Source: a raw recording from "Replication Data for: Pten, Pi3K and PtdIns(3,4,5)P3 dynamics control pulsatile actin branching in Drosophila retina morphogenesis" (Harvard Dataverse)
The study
The authors film living Drosophila retinas (pupal, inferred; exact age not recorded) and compare wild-type eyes with eyes altered in Pten, Pi3K or Rac, using reporters of junctions, F-actin, myosin II and PIP3 signalling. Pi3K makes the membrane lipid PIP3 and Pten removes it. In general, each ommatidium has four cone cells inside two primary pigment cells, surrounded by lattice cells and bristles.

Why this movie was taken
It is one of several recordings of myosin II in pten3 mutant eyes (EGUF method), with wild-type movies for comparison. Grey is Sqh::GFP, the myosin II regulatory light chain; the reporter is inferred from the file name and pattern, as the archive note says Utrophin::GFP, apparently in error. Single panel, face-on confocal z projection, smoothed; 60 frames 59.6 s apart, 0 to 58.6 min, frames 25-84 of a longer acquisition. 0.106 µm per pixel. No stimulus is recorded. Black margins look like padding. The eye is curved and the slab thin, so dark edges, shifts in visible area and fading may be focus drift or bleaching; brightness cannot be compared between movies.

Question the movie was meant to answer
In an eye lacking normal Pten, where is myosin II found in the cells and at their contacts, and does its level or the cells' shape change over about an hour?

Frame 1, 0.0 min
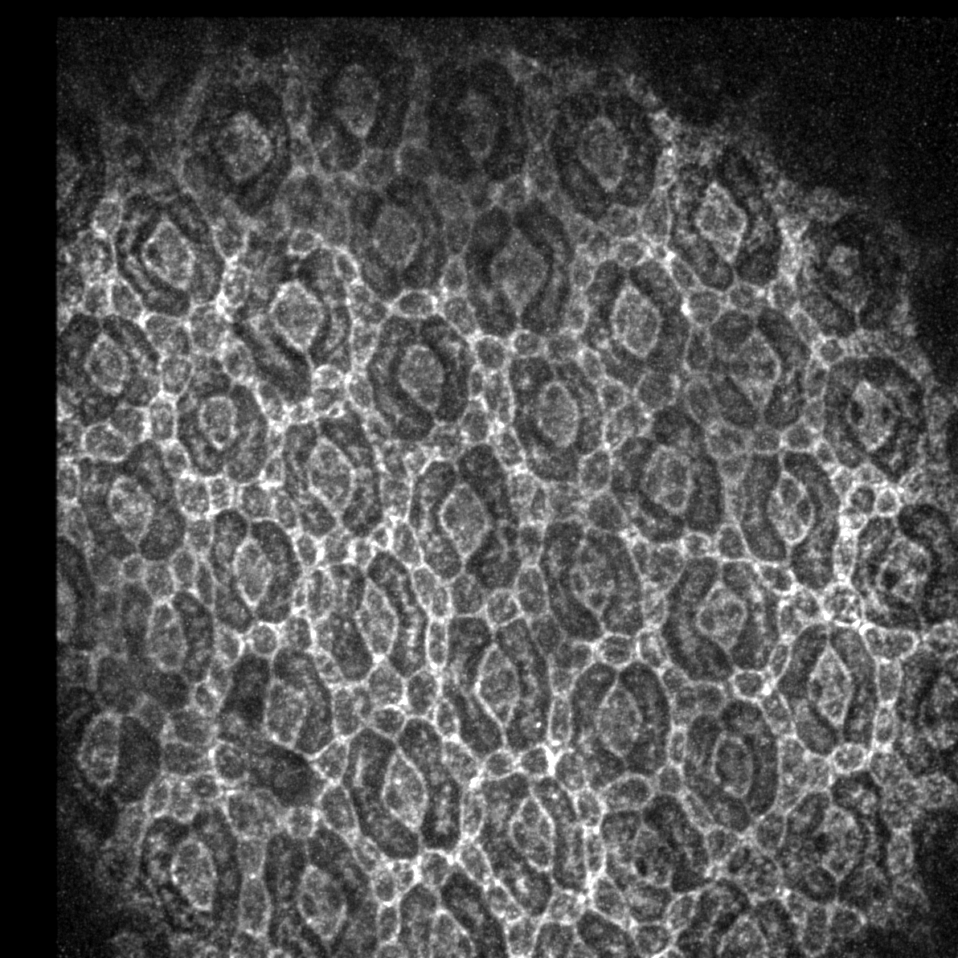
This is the apical surface of a pupal retinal epithelium, where each ommatidium has a cluster of cone cells wrapped by two large primary pigment cells and separated from its neighbours by smaller lattice cells and bristle groups. These cells adhere through apical junctions. Sqh::GFP marks the regulatory light chain of myosin II, the motor that pulls on actin to shorten contacts and tense the cell apex. In other work on this tissue, lattice contacts shorten and lengthen repeatedly as contractile myosin alternates with protrusive, branched actin. Pten normally converts PIP3 back to PIP2, so its loss should raise PIP3 and could shift that balance, perhaps through Rac. The movie tests where myosin sits without normal Pten and whether it or cell shape changes over an hour.

The ommatidia are already assembled, with most cone clusters enclosed by two primary cells. Myosin is strongest along lattice-cell borders, especially where several small cells meet, and it also outlines the cone cluster, as in wild-type eyes, where cone-primary contacts carry about twice the myosin of cone-cone contacts (PMC5443664). It is finely speckled over cone and lattice apices, sparse across the primary cells, and depleted in the middle of some cone cells, most clearly toward one margin. The lattice is irregular: many cells are rounded or polygonal and uneven in size, some more than one abreast, rather than a single row of narrow cells. That could reflect incomplete patterning or the mutation; one frame cannot separate them.

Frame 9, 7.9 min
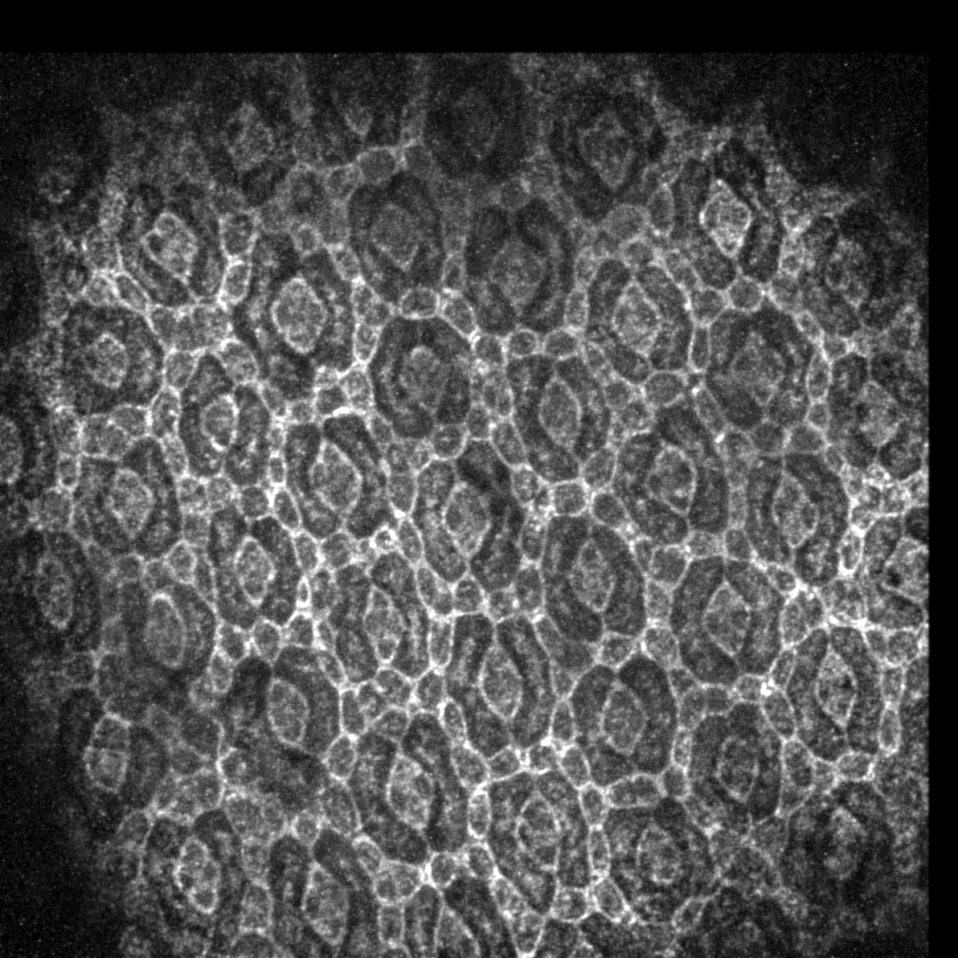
The lattice cells keep redistributing myosin over minutes, but the tissue keeps its overall arrangement. Ommatidia hold their positions, and the lattice remains irregular, with rounded cells still clustered between many of them. On one side of the eye, strong myosin accumulations where several small lattice cells meet weaken or break up, and the lattice cells there change outline, while other junctions stay or become bright. This fits local turnover of contractile actomyosin, with contacts tensing and relaxing out of step, rather than an eye-wide change in contraction. Slight changes in focal plane could contribute to the fading.

Cone clusters also vary: in one small ommatidium, the cluster looks narrower around 4 min and rounder again at 5 min, and by 7.9 min myosin is concentrated in short segments along its borders. The primary cells stay comparatively poor in myosin. Loss of Pten therefore has not frozen myosin in place, but whether its dynamics are abnormal cannot be judged without the wild-type movie.

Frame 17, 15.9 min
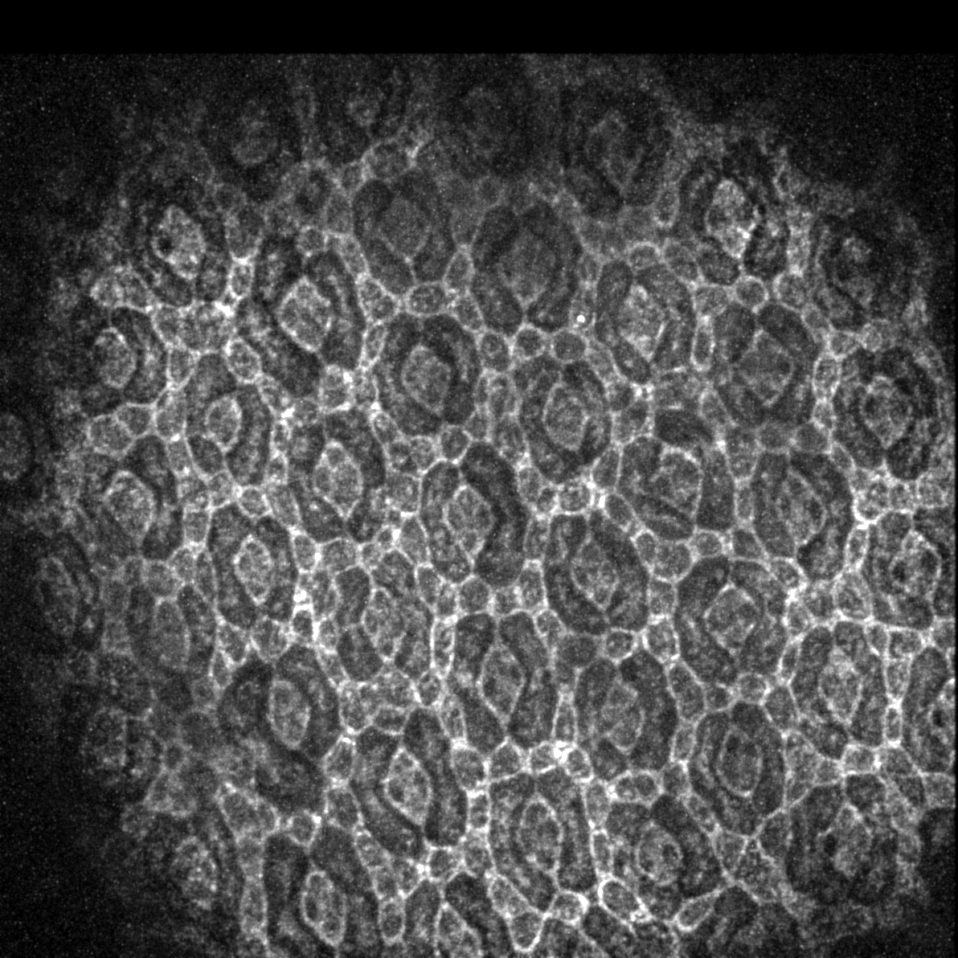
Cone and primary cells keep changing shape at their apices while the ommatidial array stays in place. In one central ommatidium, the cone cluster alternates between diamond and rounder outlines over a minute or two. A neighbour's cluster, narrow and pointed at 7.9 min, is wider and rounder by 15.9 min. Such reversals suggest a shifting balance between tension at the cone-primary border and within the cone apices, although focus may alter some outlines.

Primary cells, sparse in myosin on average, gather it in patches and bands that form and shift between frames. In one ommatidium, such a line separates one end of the sparsely labelled primary-cell area from the rest, and is clear at 15.9 min. A transient apical actomyosin band is the simplest reading; a shifted cell contact or a pinched apex could look similar, and a junction marker would be needed to tell which.

Lattice myosin still turns over locally: some bright meeting points weaken, while accumulations elsewhere persist or strengthen. The lattice remains irregular, with rounded cells still grouped, so these fluctuations have produced no clear ordering so far.

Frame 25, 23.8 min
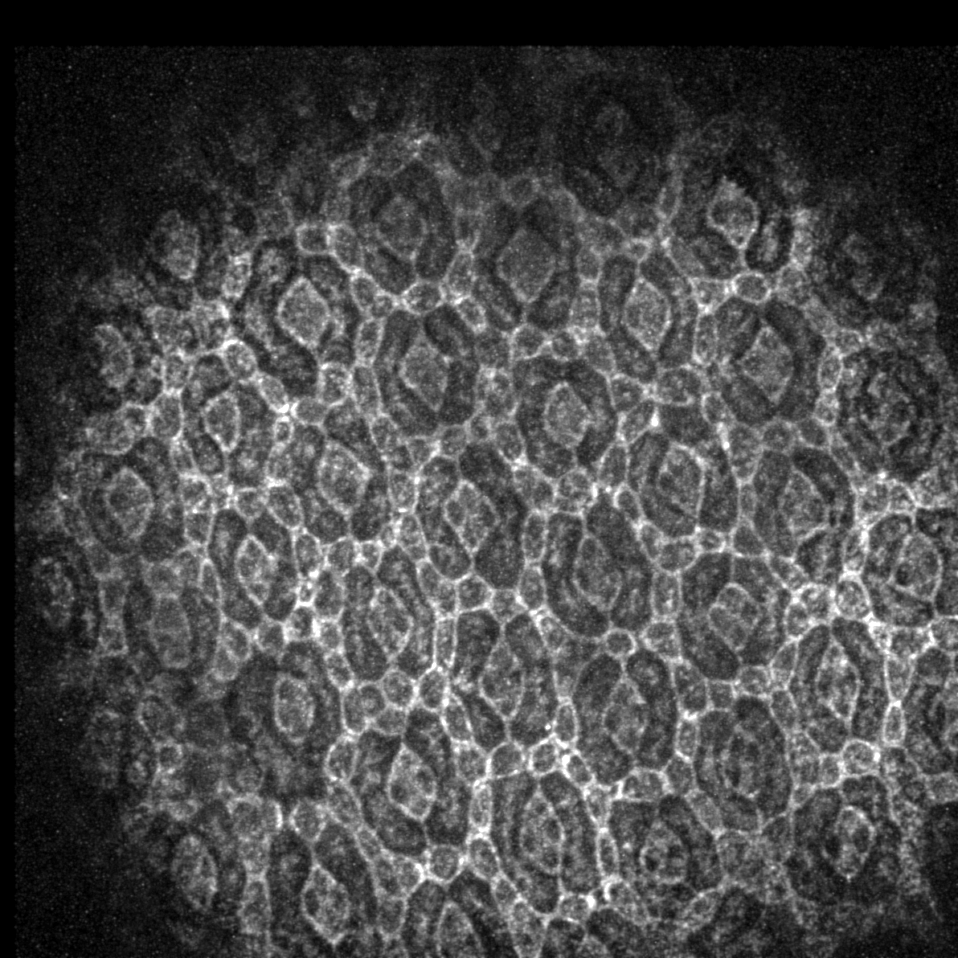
Myosin keeps gathering and dispersing across cell apices as well as along contacts, and one earlier change now looks reversible. The myosin-lined border that cut off one end of a primary cell at 15.9 min is much less distinct around 20 to 21 min, when the sparse primary apex looks continuous around the cone cluster, then is clear again at 23.8 min. A band of apical actomyosin that disperses and re-forms explains this better than a lasting exchange of contacts; whether it actually narrows the cell is not shown, and focus could contribute. In a central ommatidium, a similar band recurs near one corner of the cone cluster for most of this interval, shifting slightly. The tip of a neighbouring primary cell gains a similar speckled, bordered patch at the end.

Nearby, a few small lattice cells gather myosin across their rounded apices as well as at their edges, probably a medial actomyosin network tensing the whole apex. A strong accumulation between other lattice cells persists to about 21 min, then weakens. The lattice is still irregular, so these unsynchronised pulses have yielded no lasting rearrangement I can identify.

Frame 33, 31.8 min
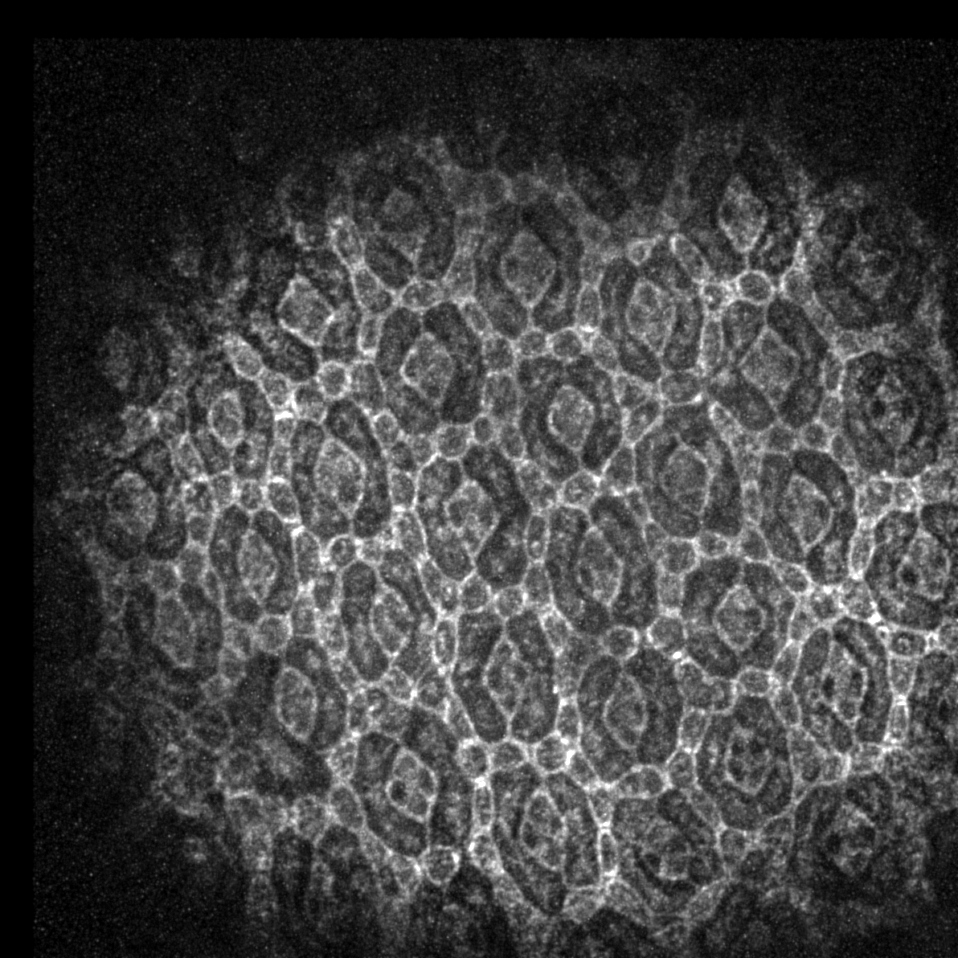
Primary cells form and lose bands of apical myosin within minutes. In a central ommatidium, the band beside one corner of the cone cluster, which had cut off part of the sparse apex at 23.8 min, is still strong at about 30 min and faint by 31.8 min, leaving a smoother primary-cell ring around a rounder cone cluster. In a neighbour, a myosin bar closes off a rounded compartment at one primary-cell tip at 27.8 min and is absent a minute before and after. The quick appearance and loss favour transient apical actomyosin over lasting contact exchange; the neighbouring cone corner points toward the band while it is strong, so the band may be pulling on that contact.

Lattice myosin turns over at different rates: one strong accumulation persists to about 28 min, then breaks up and weakens, while a nearby meeting point stays myosin-rich throughout. The small cells that had gathered myosin across their apices also lose much of it, consistent with a medial pulse ending.

Myosin-poor areas inside cone apices are not new: clusters toward one margin keep them throughout, while in more central clusters they come and go between frames. Medial myosin may have locally cleared, but a curved apex leaving the focal slab could look the same. The lattice remains irregular, without clear ordering.

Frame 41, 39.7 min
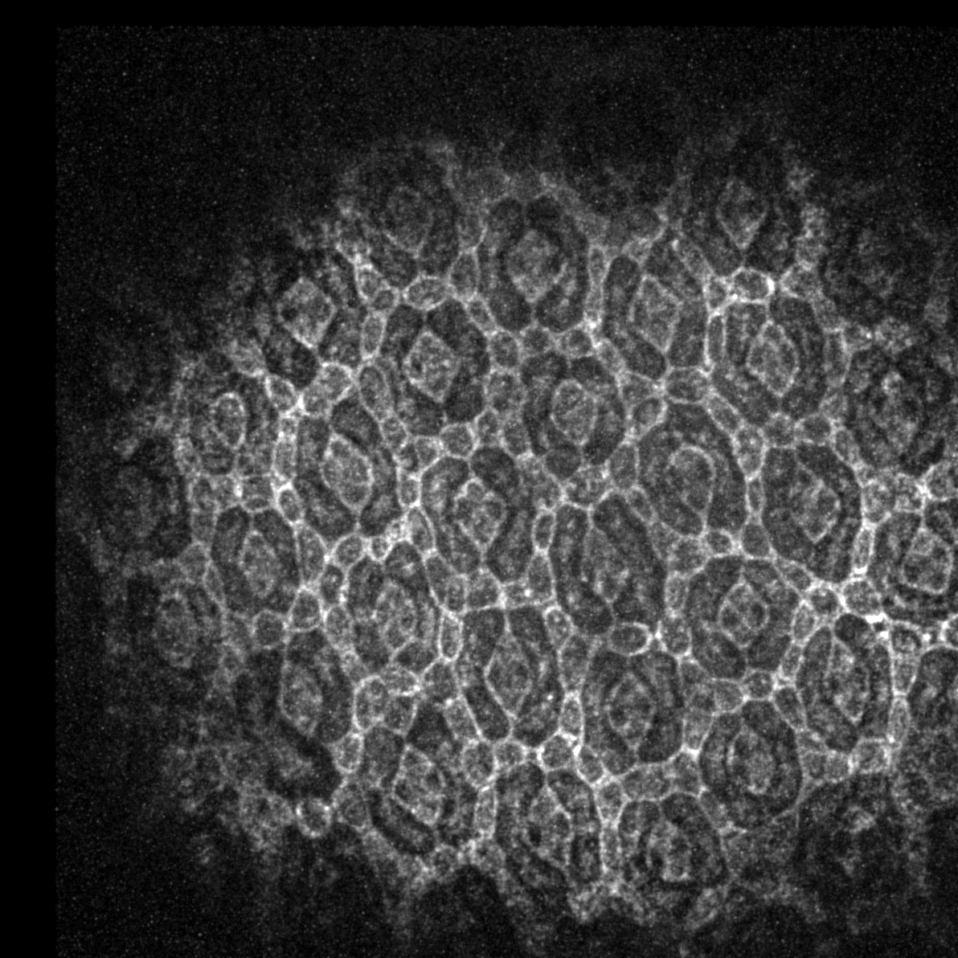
Contractile activity moves to new sites while the ommatidial pattern stays put. Between two central ommatidia, the border between lattice cells and the primary cells below them gains myosin around 36 min and flattens, as expected if actomyosin tension rises along it. A small lattice cell beside the same ommatidium is strongly outlined at about 37 min, then loses some of that myosin by 39.7 min, while the flattened border largely persists.

Primary cells again show local partitioning: in one ommatidium a rounded, sparsely labelled compartment, bounded by myosin, appears at one tip by 39.7 min, resembling the earlier short-lived bands.

Cone clusters have meanwhile been spreading slowly beneath their minute-scale fluctuations: across those traced they now average about 8% more apical area than in the first minutes. Weaker tension at the cone-primary border, or outward pull from surrounding cells, could allow this; the movie does not show which. The myosin-poor spots in one central cluster flicker from frame to frame, so medial myosin or focus changes there within a minute.

The fading periphery probably reflects focus or bleaching. The lattice remains irregular and its pulses uncoordinated.

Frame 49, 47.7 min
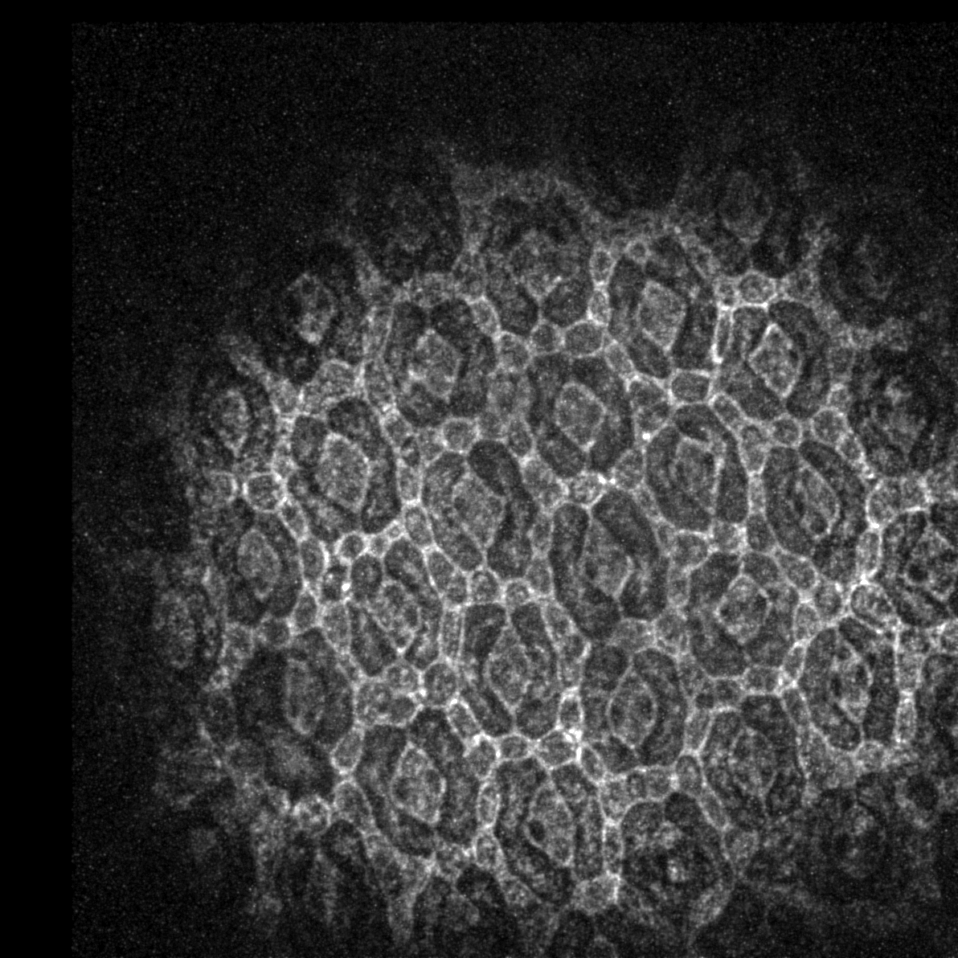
Cone clusters keep spreading their apices while lattice tension moves elsewhere. In one ommatidium toward the fading edge, the narrow, tilted cone cluster becomes a broader polygon, mostly between 40.7 and 44.7 min, and is still wide at 47.7 min. Its neighbour's cluster also ends slightly broader. Relaxation within the cone apices or a stronger outward pull from surrounding cells could cause this.

Beside the first ommatidium, lattice borders hold a strong myosin line at about 41 min that breaks up and weakens within a few minutes. A flattened lattice cell at the end of that row becomes rounded and evenly outlined. It also parts from the next cell in its row: their shared border shrinks to a point by about 45 min, and at 46.7 to 47.7 min a narrow gap opens, with strong myosin on both facing edges. Primary cells of the two flanking ommatidia probably meet there, the start of a neighbour exchange or a brief opening of one contact. The taut border described at 39.7 min is weaker and more curved, while a narrow lattice cell in another part of the eye gains myosin along its long sides.

The compartment at a primary-cell tip is no longer distinct, so that band too was short-lived. One margin loses almost half its signal while the opposite one barely changes, suggesting focal tilt rather than eye-wide myosin loss. The lattice remains irregular.

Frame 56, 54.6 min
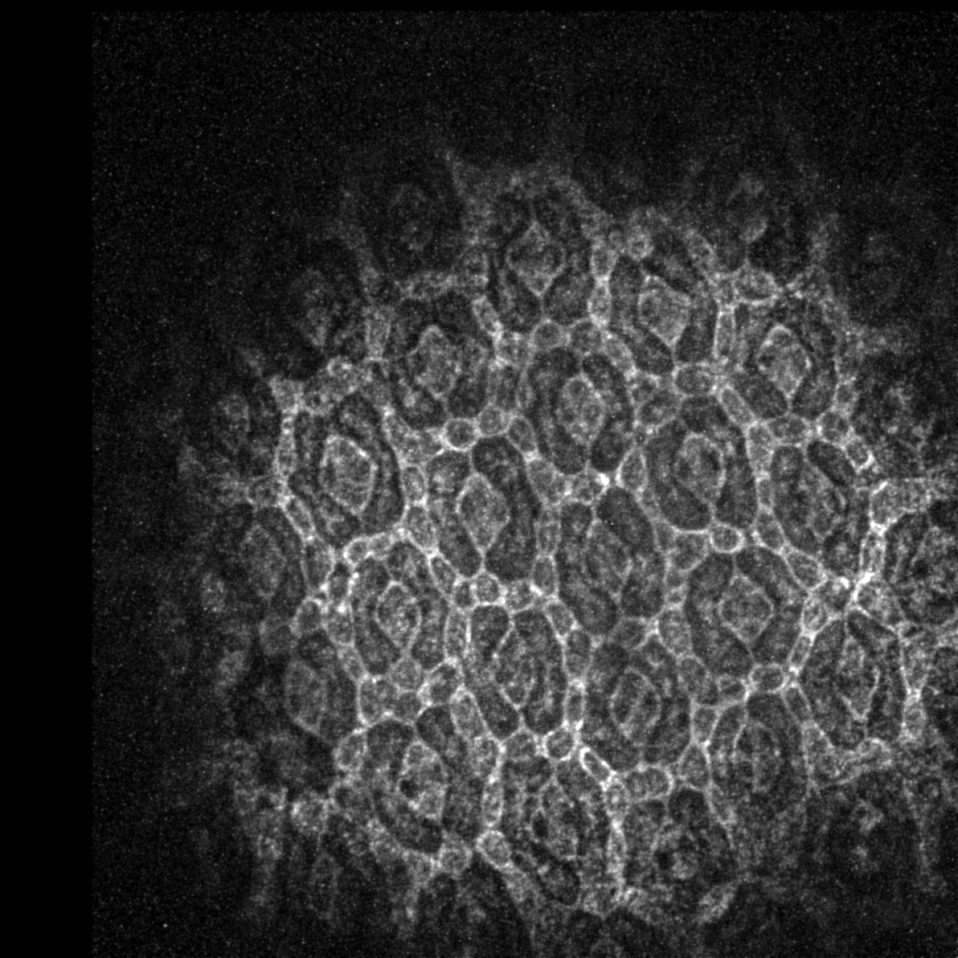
Cone clusters reach their largest size of the recording so far while primary and lattice myosin keeps building and dispersing at separate sites. Across the clusters traced, apical area now averages about 17% above the first minutes, with most enlarged and none clearly smaller. This gradual spread continues under faster, unsynchronised shape changes: one central cluster goes from broad to a narrower diamond over the interval. In the small ommatidium beside the dimming edge, myosin-lined borders partition the primary apices at 47.7 min, and by 51.6 min the primary cells form a more continuous ring; its cone cluster keeps much the same proportions, and the falling signal there limits what can be said. Less tension at the cone-primary border would let the cone apices widen, but tension was not measured.

A lattice meeting point near that ommatidium holds an intense myosin spot throughout the interval, a stable accumulation rather than a brief pulse. Elsewhere, one oval lattice cell becomes strongly outlined by 54.6 min, so myosin has shifted to its perimeter. Myosin-poor spots are again distinct in a cone cluster that has shown them on and off, though focus could contribute. Rounded lattice cells remain grouped, without clear ordering.

